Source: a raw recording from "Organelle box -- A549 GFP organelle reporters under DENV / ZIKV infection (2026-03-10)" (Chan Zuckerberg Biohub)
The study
Live A549 human lung adenocarcinoma cells, each well carrying one GFP-tagged organelle marker, were imaged in 3D every 6 h on a spinning-disk confocal: two uninfected wells, one with dengue virus and one with Zika virus.

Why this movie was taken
It is one of 16 dengue fields (well C2) with this marker, collected alongside 16 Zika and 31 uninfected fields so that organelle and cell appearance can be compared between conditions. It was not chosen for what it shows. Left: GFP-tagged H2BC21, a histone marking chromatin, as a maximum projection that may not span the cells' whole depth, with gamma 0.7; the brightest parts can saturate. Right: label-free phase of the same field, one plane. Four frames, at 0, 6, 12 and 18 h after the first; filming began a few hours after virus was added, dose not given. Scale 0.353 µm per pixel, about 210 µm per panel. No channel reports which cells are infected. Cells can move, divide or detach unseen between frames. Bleaching, drift and focus are uncorrected. Fields of one well may overlap and are not independent replicates.

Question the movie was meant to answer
In a well given dengue virus, do the chromatin signal, the nuclei and the cells' shape or number change over 18 h, and does any change differ from uninfected wells?

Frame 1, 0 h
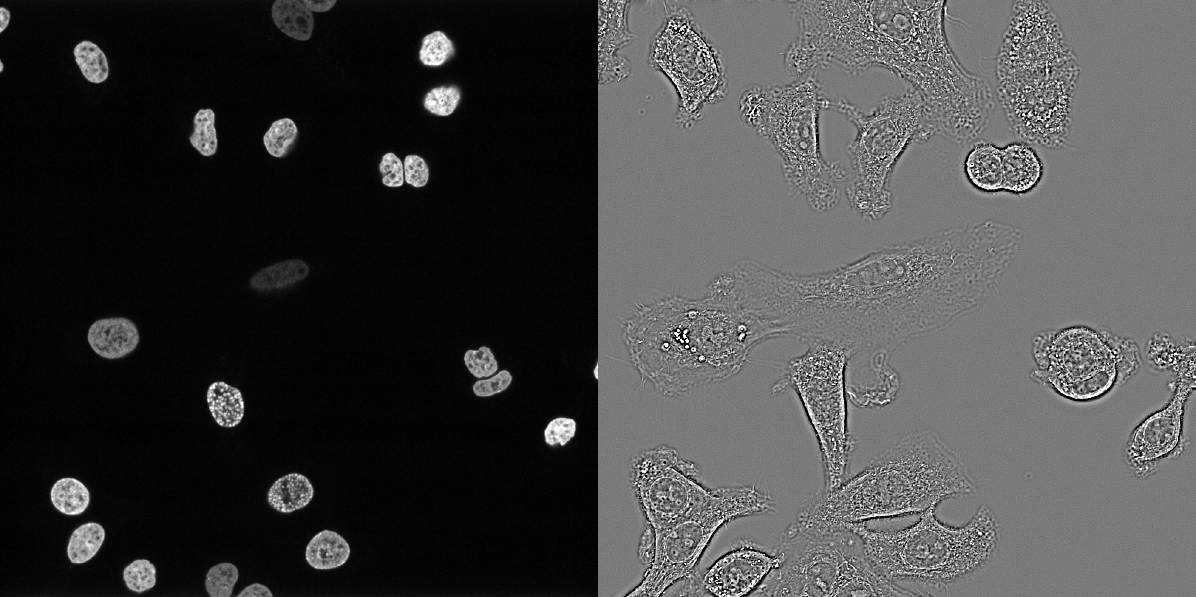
These A549 lung epithelial cells carry H2BC21-GFP, a core histone that is wrapped with DNA into nucleosomes, so its signal maps chromatin packing and, through mitosis, the condensed chromosomes. Phase shows the cell bodies around the nuclei. Dengue virus copies its RNA on remodelled ER membranes in the cytoplasm, so any nuclear effect would be indirect or come from viral proteins that enter the nucleus; in other work, capsid and NS5 do, and capsid binds histones. The experiment asks whether chromatin, nuclei or cell number shift over 18 h, though no channel shows which cells are infected.

A few hours after virus addition, the culture is sparse, mostly spread and still proliferating. Most nuclei are in interphase, with smooth outlines and dark gaps that are probably nucleoli. One tightly joined, rounded pair with a nucleus in each half is probably finishing division. Two nuclei in the lower half have chromatin gathered into many bright granules, possibly early prophase condensation, although stress or another chromatin state could look similar. A rounded, blebbing cell containing two closely apposed nuclei may be binucleate, recently divided or stressed. The dim nucleus in the long, flat cell probably reflects low reporter expression and spreading, so brightness alone cannot report chromatin compaction between cells.

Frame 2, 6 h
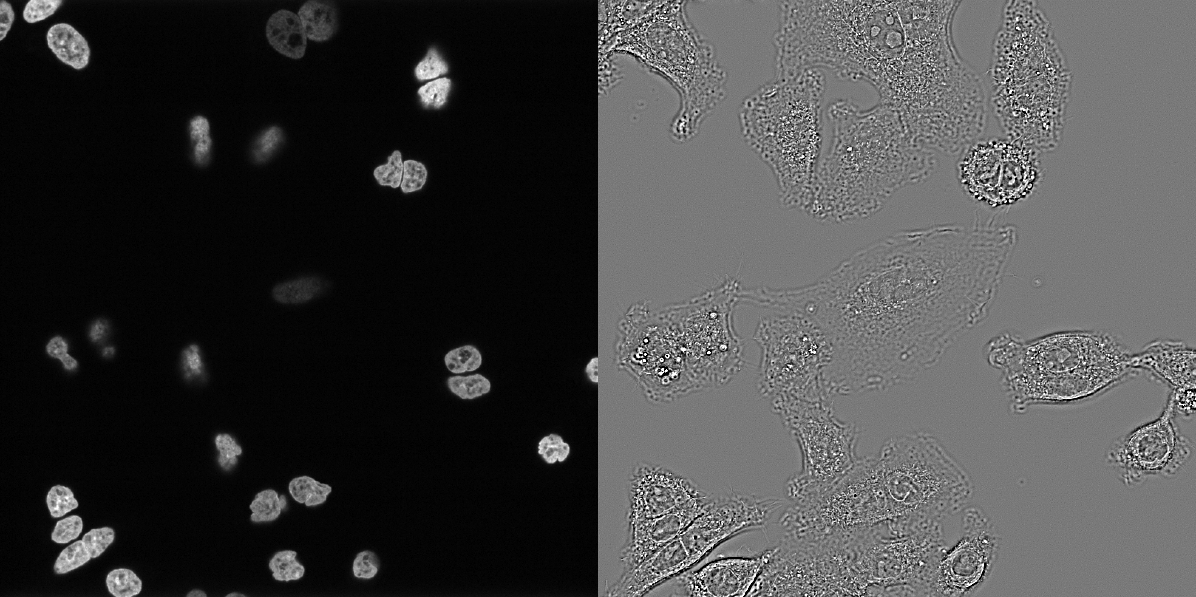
The culture kept proliferating, and the granular chromatin seen earlier now reads more convincingly as prophase: where each of the two granular nuclei lay, there is now a pair of interphase nuclei. Two nuclei at the lower left have become four, with straight boundaries between sister cells. A third nucleus in the lower half, not granular at 0 h, has also given way to two, one in a flat cell and one in a small rounded cell. Mitosis itself fell between frames.

Several probable daughters have lobed or indented nuclei. The vesicle-rich cell's large oval nucleus has probably divided too, leaving a dumbbell-shaped nucleus, a blurred one and a small separate chromatin body, possibly a micronucleus. Faulty chromosome segregation could explain this, but blur limits the reading, and such errors also occur in uninfected cancer cells, so they cannot be assigned to dengue.

The rounded pair now shares one round outline, but a line still lies between its nuclei in phase, as expected if tightly pressed daughters remain together; failed cytokinesis is possible but not shown. The blebbing cell has respread with both nuclei intact, so it was not dying; whether it is one binucleate cell or two pressed together is unclear.

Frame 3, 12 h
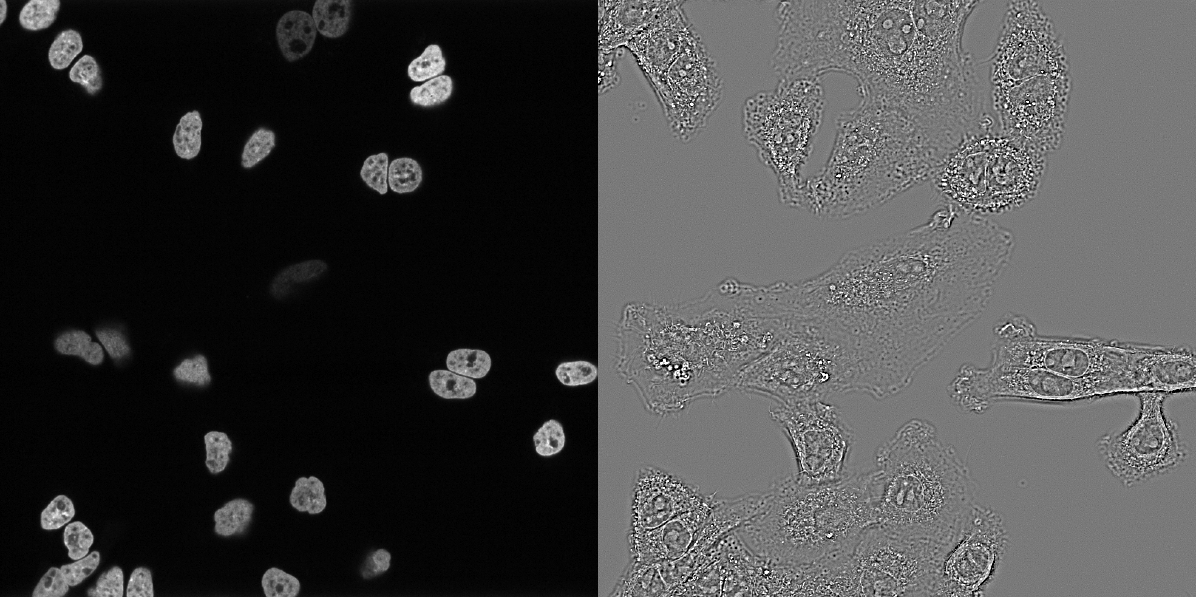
The culture is still dividing and none of the followed cells has clearly died. A single oval nucleus at the upper left has given way to two neighbours with a fine line between them in phase, and another at the bottom edge to an apposed, mirror-like pair. Both are probably recent divisions, although drift or entry from outside the field could explain the second.

Nuclei that were angular or indented at 6 h are often larger and smoother, with clearer nucleolar gaps, as expected when daughters decondense chromatin and expand during G1; sharper focus may contribute. Some lobing persists, so not all of it was transient. In the vesicle-rich cell the dumbbell nucleus has enlarged into a bilobed one beside its partner. The separate small body is no longer seen, which weakens my micronucleus reading: it may have been part of the blurred nucleus. The long, flat cell is still spread, but its dim nucleus is now bent and partly out of focus.

The formerly blebbing cell now looks like two elongated cells side by side, because a boundary runs between its nuclei and on into the cytoplasm beyond them. The rounded cell is spreading again with both nuclei pressed along a flat interface, where a line is still visible, so failed cytokinesis remains unproven. None of this points specifically to dengue.

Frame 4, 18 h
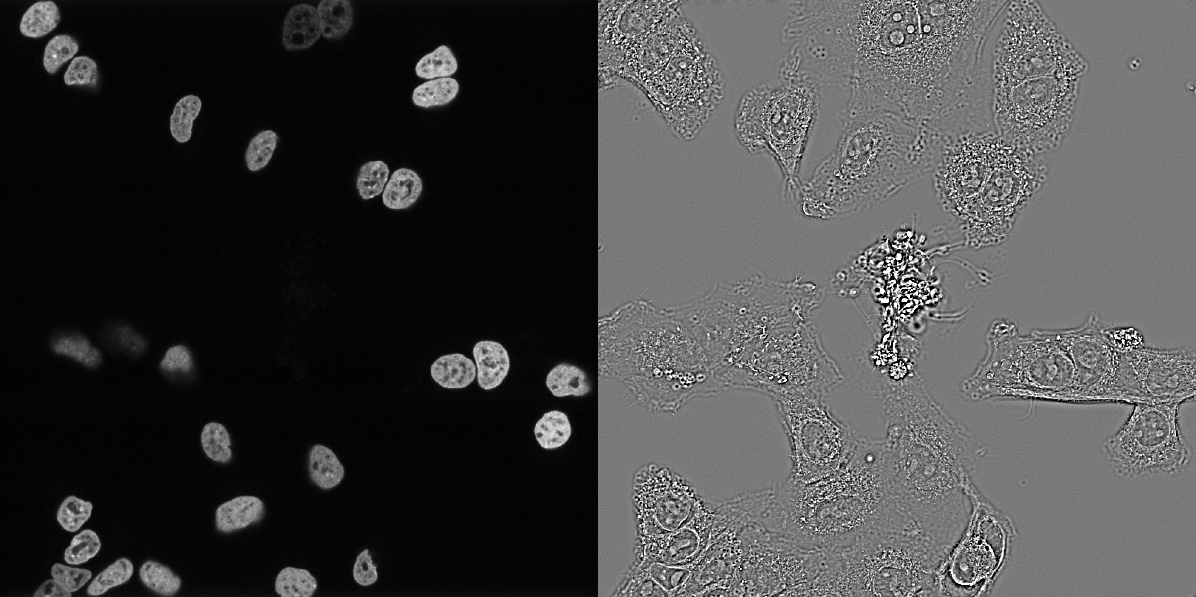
The long, flat cell with the dim nucleus has died. Where it was spread at 12 h, phase now shows a collapsed cluster of blebs and fragments with thin fibres trailing outward, probably left as its edges retracted. This resembles apoptosis, in which caspases dismantle the cytoskeleton and nucleus, although secondary lysis or another lytic death could look similar. Its H2BC21 signal is only a faint haze spread over the debris, roughly a fifth of what the nucleus gave at 12 h, rather than compact bright fragments. The chromatin was probably broken up and dispersed, though debris outside the projected depth could be missed and autofluorescence could add to the haze. Dengue can trigger apoptosis in other work, but one death of unknown infection status cannot be attributed to it.

The neighbours remain attached, with interphase chromatin and no clear new division. The small rounded cell near the lower edge has drawn in sharply and its compact nucleus is now teardrop-shaped; stress or ordinary retraction could do this. The deeply lobed nucleus in the lower half has become a smooth oval, so its lobing was transient. The rounded cell has spread further with its nuclei still apposed and a line between them in phase, so two joined daughters and one binucleate cell both remain possible. The vesicle-rich cell's nuclei are too defocused to judge.

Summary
H2BC21-GFP enters nucleosomes, so it reports chromatin organisation, while phase shows whether cells spread, divide or die. Dengue copies its RNA in the cytoplasm, so nuclear effects could come through stress, cell-cycle changes or viral proteins that enter the nucleus; capsid, for example, binds core histones in liver cells (PMC3164731). At 0 h most nuclei were in interphase and two had granular chromatin. By 6 h each granular nucleus had been replaced by a pair, two lower-left nuclei by four, and another in the lower half and probably the vesicle-rich cell's nucleus by two each, so division continued through unseen mitoses. The blebbing cell respread with both nuclei. At 12 h an upper-left nucleus and one at the bottom edge had also become two, while many indented nuclei had enlarged and smoothed, consistent with chromatin decondensing in G1. Between 12 and 18 h the long, flat cell died, leaving fragments with roughly a fifth of its H2BC21 signal. Most other followed cells survived, and the deeply lobed nucleus became oval. The initially rounded pair spread out with its nuclei still apposed.

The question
This movie answers it only partly. Chromatin, nuclear shape and cell shape did change, but mostly as expected for proliferating cells: granular chromatin at 0 h, probable daughters at 6 and 12 h, and smoother nuclei by 12 to 18 h. Visible nuclei rose from about 25 to 31 by 6 h, stayed there at 12 h and fell to about 29 at 18 h, through one death and a loss at the field edge. Chromatin contrast within nuclei showed no sustained, field-wide change; nuclear brightness fell, but it fell in uninfected fields too, with focus and bleaching uncorrected. In three uninfected fields, detected nuclei rose about 1.6 to 1.7-fold over 18 h, more than the 1.3-fold detected here by the same count, but another dengue field rose about 1.8-fold, so the slower rise here cannot be called a dengue effect. Lobed nuclei, granular chromatin and a persistently rounded pair also occurred without virus. A collapsed cell like the one here was not seen in those three fields, but one death is too few to compare. Infection status is unknown and the single dengue well has no replicate.

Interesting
1. Paired nuclei stay inside one apparent outline, but phase argues against assuming failed cytokinesis. In the formerly blebbing cell a boundary ran between the nuclei and beyond them at 12 h, and a line lay between the rounded cell's nuclei from 0 to 18 h. Tightly pressed daughters are likely in the first and plausible in the second, where apposed nuclear envelopes could give the same line. An uninfected field held a similar rounded pair for 18 h. Confidence is moderate. A membrane marker with frequent imaging would settle it.

2. The dying cell left only faint, scattered H2BC21 signal, without bright condensed fragments. Its chromatin may have dispersed during late apoptosis or lysis, but its nucleus was dim beforehand and debris may lie outside the projection. An uninfected field did show a nucleus broken into compact bright bodies, so such fragments can be detected when present. I am confident of death, not of its type. Caspase and membrane-integrity dyes, with NS3 or dsRNA staining, would test mechanism and infection.

3. Lobed or indented nuclei, including probable daughters, often became smooth over 6 to 12 h, and paired nuclei kept enlarging: the formerly blebbing cell's two grew from about 240 to 410 µm² of combined projected area, the rounded cell's from about 230 to 350 µm², over 18 h. This may reflect nuclear envelope expansion and chromatin decondensation after mitosis, although flattening as cells respread would also widen them. Confidence is moderate, because focus varies. Lamin imaging every few minutes, with a cell-cycle reporter, would test it.

